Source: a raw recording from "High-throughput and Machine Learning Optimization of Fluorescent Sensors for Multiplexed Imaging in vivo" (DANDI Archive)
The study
The project optimizes genetically encoded calcium indicators and asks how well they report neuronal activity in living mice. Neurons in primary visual cortex express one green or red indicator; several fields per mouse are filmed by two-photon microscopy, during spontaneous activity (green) or drifting-grating visual stimulation (red).

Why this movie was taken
It is one of many recordings collected to assess the sensors, not chosen for its content, and may be uneventful. Mouse C3 (about 90 days old, sex unknown), site 1, field 4; neurons express jRCaMP1b, a red indicator that brightens as calcium rises with firing. Excitation 1100 nm. Left: fluorescence in gray, fixed contrast. Right: dF/F in the same field against each pixel's 25th percentile in this clip, from -3.1% (black) to +12.5% (white); its fine flickering grain is noise. Gratings are shown, but their times and directions are not in the file. The clip is an excerpt (raw frames 3324-5123 of 9640, 30 per s), 12 averaged per frame: 150 frames, 0.4 s apart, 0 to 59.6 s. The right panel is also smoothed in space and over 3 frames, so brief or small changes are blunted. Motion and bleaching are uncorrected. Scale and depth are not given; orientation may be rotated or mirrored.

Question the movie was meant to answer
Does jRCaMP1b fluorescence change in this field during grating stimulation, and if so where and when?

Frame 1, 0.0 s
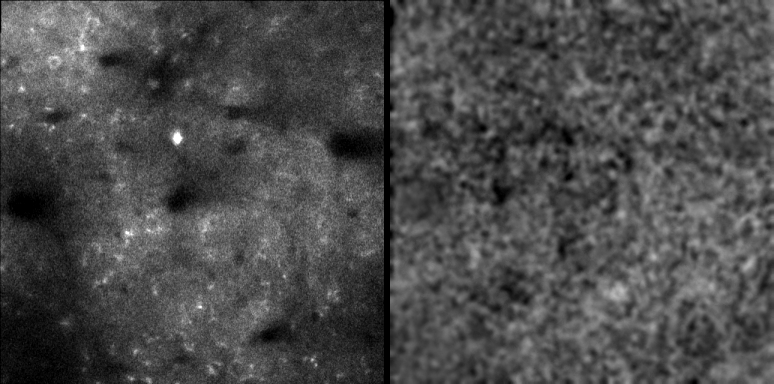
This is a patch of primary visual cortex in a living mouse, where neurons make jRCaMP1b, a red protein that brightens when calcium binds its calmodulin domain. Spikes open voltage-gated calcium channels, and pumps and exchangers then clear the calcium over a longer time, so each burst of firing should leave a fluorescence rise that outlasts it. Many visual cortex neurons prefer particular grating orientations or directions, so stimulation could recruit scattered cells, or raise calcium across the neuropil, the mesh of axons and dendrites between cell bodies.

At this moment most of the jRCaMP1b signal comes from that neuropil, which forms a diffuse haze with few clear cell bodies; a small ring near one corner may be a soma with an indicator-free nucleus. The larger dark gaps are probably blood vessels, which contain no indicator, and shadows of vessels above. The bright specks could be neurites, indicator aggregates or autofluorescent granules, and their brightness alone does not mean activity.

No cell is strongly active, but the neuropil sits slightly above baseline, by about 2% overall and more in the lower field than in the upper. It could be the tail of a response that began before the clip, though one frame cannot show that. One small patch in the lower part of the close-up is raised a further few percent, perhaps a weakly active soma or neuropil, but other noise peaks in the frame are almost as high.

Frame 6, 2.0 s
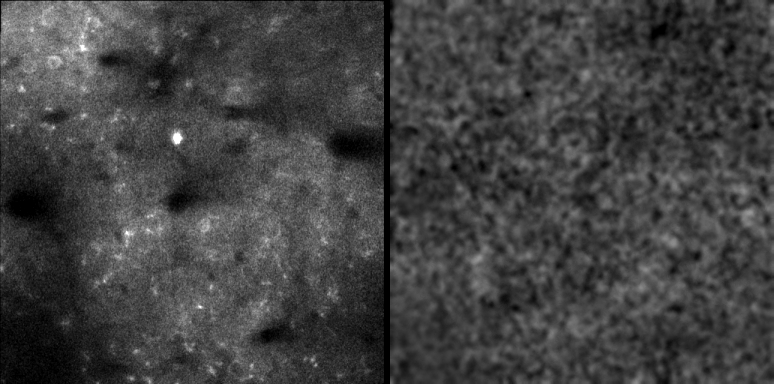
The neuropil loses a little calcium signal over these two seconds, from about 1.8% to 0.8% above baseline and most in the lower field away from the cluster of bright specks, and no new response begins. A fall that levels off this quickly suits the tail of an earlier shared response as pumps and exchangers clear the ions. The tissue does not shift sideways, so lateral movement is not the cause; bleaching could add a little.

The small raised patch noted at the start is still there at 0.4 s but has sunk into the surrounding tissue by 0.8 s. Its fading could be the end of a weak local calcium rise. The first two time points share averaged data, though, so its brief persistence does not rule out noise.

From about 1.6 s, a faint rise appears beside a cluster of bright specks elsewhere in the lower field. It is no taller than other noise peaks in the field, so it may be weak activity in neurites or nothing at all, and it needs to grow or recur before it counts as a response.

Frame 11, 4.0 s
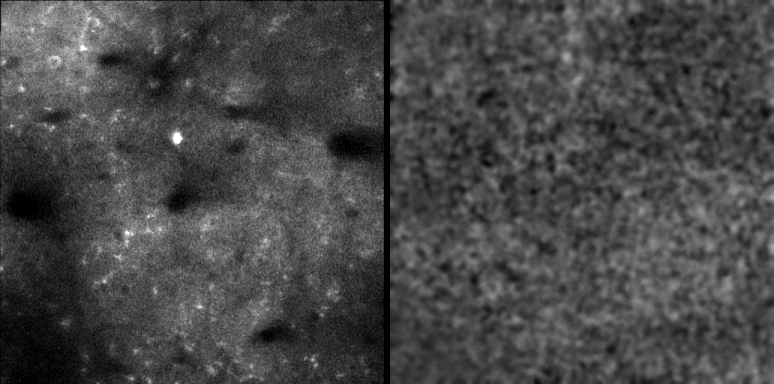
The neuropil begins a weak, shared brightening, strongest in the lower part of the field on the side away from the cluster of bright specks but present in the upper field too. Its dF/F reaches a low at 2.8 to 3.2 s, lifts from about 3.6 s and is broadest at 4.0 s, by roughly 1 to 1.5%. No cell body stands out within the lower-field rise, so the signal probably sums small calcium rises in many axons and dendrites, as when shared input reaches a local population. It climbs for only about a second and stays small, so a spontaneous fluctuation or a change in arousal seems as likely as a grating; published work with this sensor showed each grating for 4 s (PMC4846379). Slight axial movement or a change in blood volume could also brighten tissue this broadly.

The faint rise beside the specks has faded by 2.8 s without growing, so it does not count as a response. A small spot near the vessels in the upper field at 4.0 s stands about 4% above its surroundings, too new to interpret.

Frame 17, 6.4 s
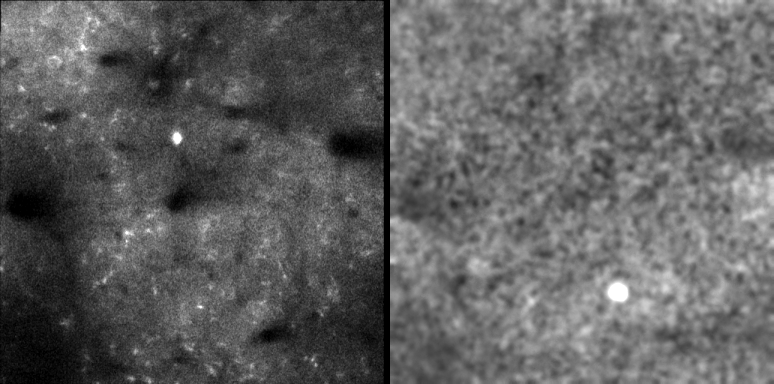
One compact source in the lower field, probably a neuronal cell body, fires strongly enough to give the first clear local calcium rise. Fluorescence there jumps between 5.6 and 6.0 s to about a third above rest and holds to 6.4 s, well past the 12.5% display limit; the smoothing makes the onset look up to about 0.4 s early, and with saturation it inflates the apparent size. At rest the source is slightly dimmer than the tissue around it, as expected of a cell with modest expression buried in neuropil. A burst of spikes is the likely cause, letting in calcium faster than pumps clear it.

The neuropil brightens across the field from 5.6 s, reaching about 4% and strongest beside the large dark vessel at the edge. Shared input, perhaps from a grating or arousal, could drive both cell and neuropil. Sideways movement is not the cause, because the tissue stays in register. Blood absorption is an unlikely one, since in mouse visual cortex a calcium-insensitive protein dims on average during gratings (PMC12119086). The weak brightening noted at 4.0 s had only partly faded by 4.8 s, before this much larger and steeper rise began.

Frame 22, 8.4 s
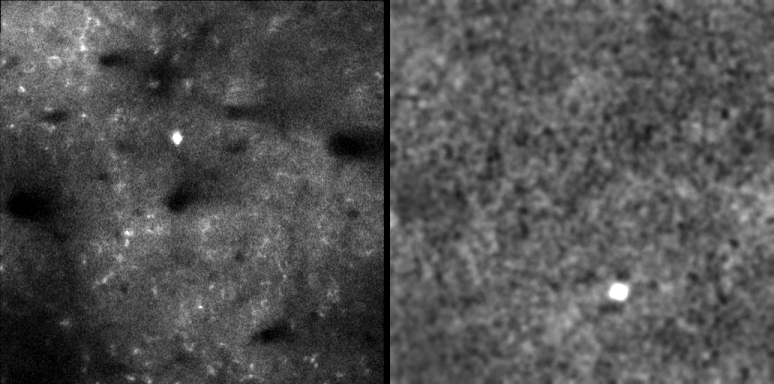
The compact source, probably a neuron's cell body, keeps its calcium high for about two seconds and then starts to recover. Its fluorescence holds roughly 30 to 40% above rest through 8.0 s, and at 8.4 s takes its first step down, to about 28%. A flat plateau that gives way to a decline points to firing that continued until about 8 s, rather than to one early burst being cleared slowly.

The neuropil's broad rise eases after 6.4 s, from about 4.2% to a shoulder near 3.3% between 7.2 and 8.0 s, and is still at 2.6% at 8.4 s. Many fine processes therefore still hold raised calcium, as expected if their shared input continues. The rise is close to proportional to resting brightness, which argues against stray light from the screen, an additive signal.

A fainter spot near the large edge vessel appears at 6.8 s, peaks at 7.2 to 7.6 s about 5% above its surroundings and has faded by 8.4 s. It is probably a weakly active soma or neurite, since the vessel border itself does not shift.

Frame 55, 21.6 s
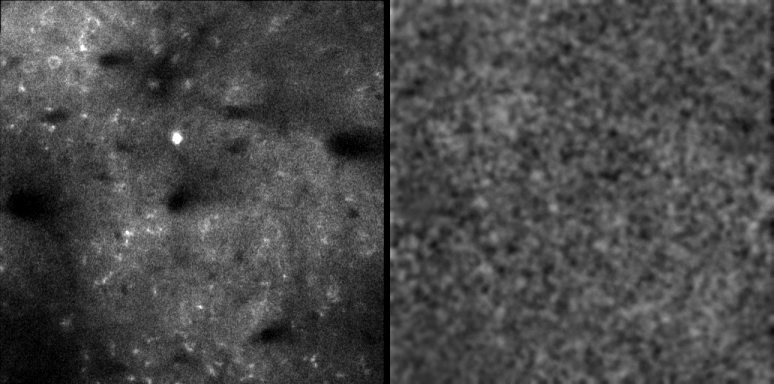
The first bout clears and a second passes through the field, with different cells taking part. The neuropil drops steeply between 8.4 and 9.6 s and stays low to about 12.8 s, while the first neuron's calcium, roughly halved by 9.0 s, is back near baseline by about 10.8 s. From 13.2 s the neuropil rises again, reaching about 3.7% at 14.4 to 14.8 s. A new compact source, probably another cell body, brightens from 14.0 s beside a small vessel opposite the large edge vessel. It remains strong through 17.2 s, when the neuropil has already fallen, weakens by 18.0 s and is nearly gone by 18.4 s. Two fainter sources follow a similar schedule, one near the upper central vessel and one in the lower field on the side of the large edge vessel.

By 18.4 s the neuropil is back at baseline. Shared input recruiting different neurons each time would fit gratings of changing direction, but spontaneous activity could too. The tissue stays in register, so sideways movement does not explain the broad component. The neuropil lifts slightly again at 21.6 s without a clear active cell, possibly the start of a third bout.

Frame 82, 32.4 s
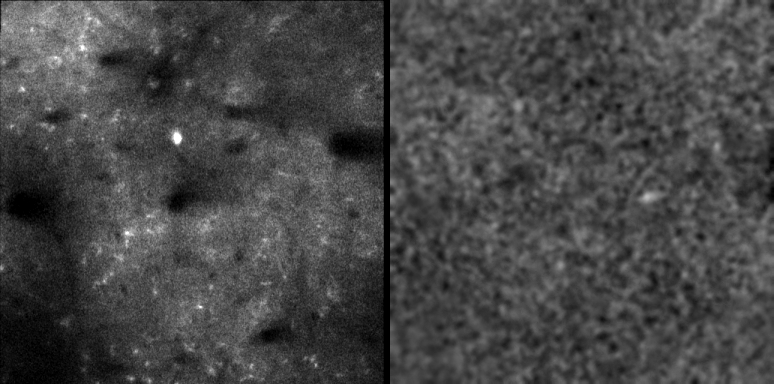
Two more bouts of calcium activity cross the field, confirming that the slight lift at 21.6 s was the start of a third. The neuropil peaks near 3.7% at 22.4 s, as high as in the second bout. A compact source, probably a cell body, brightens at the end of the chain of bright specks, is strongest at 23.6 to 24.0 s and is gone by 25.2 s with the neuropil. The second bout's leading cell also responds weakly here, at its old site beside the small vessel. The tissue then stays low apart from a brief lift of about 1% at 26.4 s. At 30.4 s the neuropil reaches 4.8%, its strongest so far, and a different compact source brightens on the side toward the large edge vessel. By 32.4 s the neuropil has lost about two thirds of its rise while that source stays raised.

The bouts now fall about 8 s apart, each with its own prominent source. That regularity favours repeated gratings recruiting differently tuned neurons over irregular spontaneous firing. It also matches published work with this sensor, in which a 4 s blank and a 4 s grating alternated (PMC4846379), though without stimulus times here it is not proof.

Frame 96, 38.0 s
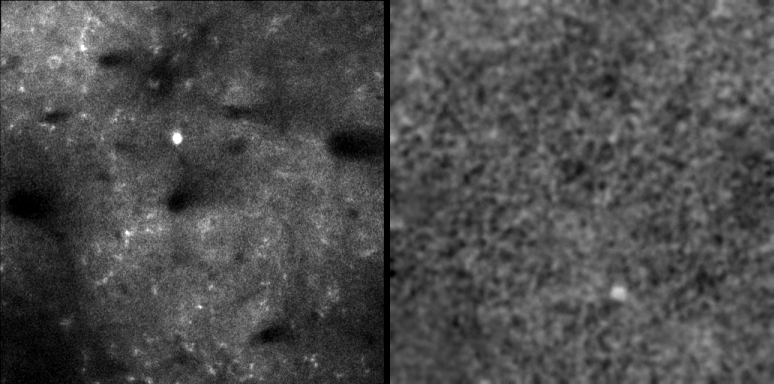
The tissue finishes clearing calcium from the fourth bout, then a fifth begins. The source toward the large edge vessel holds its local rise, about 5 to 6% above its surroundings, until 33.6 s and then loses most of it by 34.8 s. A level signal followed by a quick fall suggests it kept firing for about two seconds after the neuropil had dropped, rather than clearing a single early load slowly. The neuropil itself pauses in its fall near 33.2 to 33.6 s and reaches its low at about 36.0 s.

It is still low at 37.2 s, but by 38.0 s it has lifted across most of the field, and a compact source, probably a cell body, is bright in the lower field. It lies at the same place as the first responsive neuron, so this is probably the same cell firing again. A fifth bout again about 8 s after the last strengthens the case for repeated gratings. The tissue stays in register as the broad lift begins, and the compact source rises well above it, pointing to local firing.

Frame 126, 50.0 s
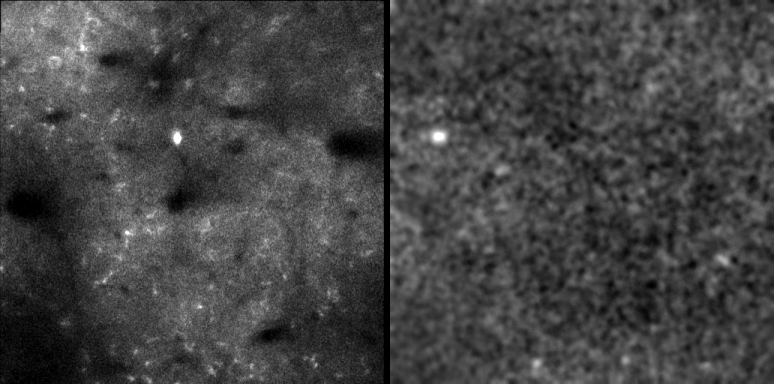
The fifth bout peaks and clears, then a sixth recruits a different set of cells. The lower-field neuron is strongest from 38.8 to 40.8 s, about 20 to 27% above rest and so weaker than its first response. Fainter sources accompany it elsewhere in the field. It falls from 42.4 s and is nearly gone by 43.6 s, as pumps remove calcium. The neuropil sinks to its lowest so far at 44.0 s, but bleaching cannot explain a fall that reverses by 46.0 s.

At 46.8 s the neuropil is raised to about 3.4% and a compact source shines near a small vessel opposite the large edge vessel, where the second bout's cell lay. The fainter source in the lower field near the large edge vessel returns with it. So responders of the first two bouts have each returned after about 32 s, four bouts later, as a repeating sequence of gratings exciting tuned cells would produce.

Both sources and the neuropil dip together at 48.0 to 48.4 s and recover by 49.2 s, and the leading source is still strong at 50.0 s as the neuropil falls. The shared dip suggests a brief lapse in common drive followed by renewed firing. A shift in focal plane is less likely, because the specks keep their sharpness.

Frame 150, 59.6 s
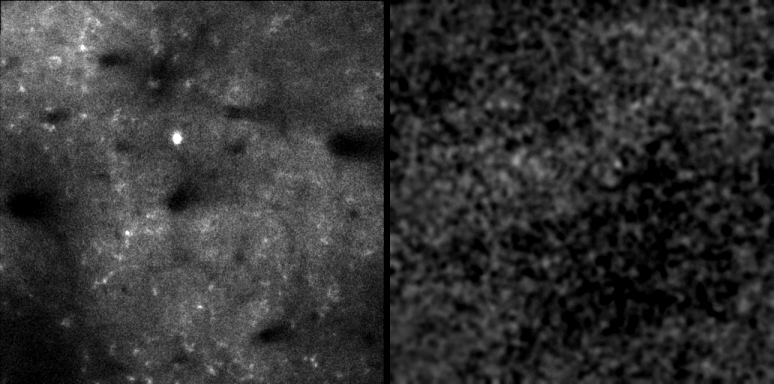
The sixth bout clears and a seventh crosses the field, again about 8 s after the last. The source still strong at 50.0 s has lost most of its signal by 51.6 s. The neuropil stays low through 53.2 s, is raised across almost the whole field from 54.4 s, near 4% at 55.2 to 56.4 s, and is low again by 58.0 s.

Several compact sources accompany this bout. The strongest is a new one, between the field's centre and the large edge vessel, which peaks at 55.2 s. Another lies at the end of the chain of bright specks, at the same place as the third bout's cell and weaker now. A third return after about 32 s strengthens the case for a repeating sequence of gratings exciting tuned neurons. The sixth bout's leading cell responds again, at roughly half its earlier strength, as a cell tuned broadly enough to answer two successive gratings would.

By 59.6 s the neuropil lies below baseline, most deeply in the lower field, by about 1.7%. Reduced activity, vessel dilation, bleaching or axial drift could contribute. So jRCaMP1b does report local, recurring responses here; stimulus times would be needed to prove visual drive.

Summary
Neurons in this patch of visual cortex let in calcium when they spike, and jRCaMP1b brightens until pumps and exchangers clear it. Most of the signal comes from neuropil, whose calcium rose by about 3 to 5% in seven bouts, starting near 5.6, 13.6, 21.6, 29.6, 38, 46 and 54.4 s and falling back between them; the clip probably opens on the tail of another. Compact sources, probably cell bodies, rose well above it. The strongest, in the lower field, held 30 to 40% above rest from 6.0 to 8.0 s, was back near baseline by about 10.8 s, and responded again, more weakly, from about 38 to 43 s at the same place. Other sources led at 14.4 to 17.2, 23.6, 30.4 to 33.6, 46.8 to 50.0 and 55.2 s; those of bouts two and three returned in bouts six and seven. Several signals held a plateau and then fell within about a second or two, so firing probably lasted through much of each bout. The tissue therefore shows a shared rise with changing local responders. The troughs deepened late, most in the lower field.

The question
Yes, jRCaMP1b fluorescence changes during this grating session, both across the neuropil and in scattered compact sources, at the times above. Visual drive is well supported, though not proven without the stimulus log. A published protocol for this sensor alternates a 4 s blank with a 4 s grating, eight directions 45 degrees apart, five times each, for 320 s (PMC4846379). This recording lasts 9640 frames, or 321 s, and on that schedule gratings would run at 5.2 to 9.2 s, 13.2 to 17.2 s and every 8 s after, which is when the field rises. In five other recordings of this project, from this mouse and another, the field signal is also higher in the same half of an 8 s cycle counted from the recording's start, which spontaneous activity would not do. The tissue stays in register within a tenth of a pixel, and dim tissue gains less than bright tissue, unlike stray screen light. Blood absorption would more likely dim than brighten the field, since a calcium-insensitive protein falls on average during gratings (PMC12119086). Small axial movement cannot be fully excluded, but the specks stay sharp.

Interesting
First, responders return four bouts later. Patterns of local activity resemble each other most at four bouts apart or between neighbours, here and in most of the other recordings. If the eight directions run in 45-degree order, four steps is a half turn, and orientation-tuned cells would answer both opposite directions. A cycle of only four stimuli would look the same; stimulus logs or a full recording would separate them.

Second, some cells answer neighbouring bouts, as broad tuning would allow. The cell that leads bouts two and six also responds weakly in three and at about half strength in seven. The lower-field cell's site is faintly raised at 0.0 s and 30.4 s, each in the bout before a strong response and themselves four bouts apart. Confidence is fair for the first cell and low for the second, whose faint rises are near noise; averaging many trials would show it.

Third, the neuropil's troughs deepen late, from about 44 s. Bleaching alone would not leave the trough before 30 s higher than the one near 10 s. Lower activity, vessel dilation, bleaching or axial drift could each contribute, and I cannot choose; a calcium-insensitive red protein and vessel diameters would separate them.

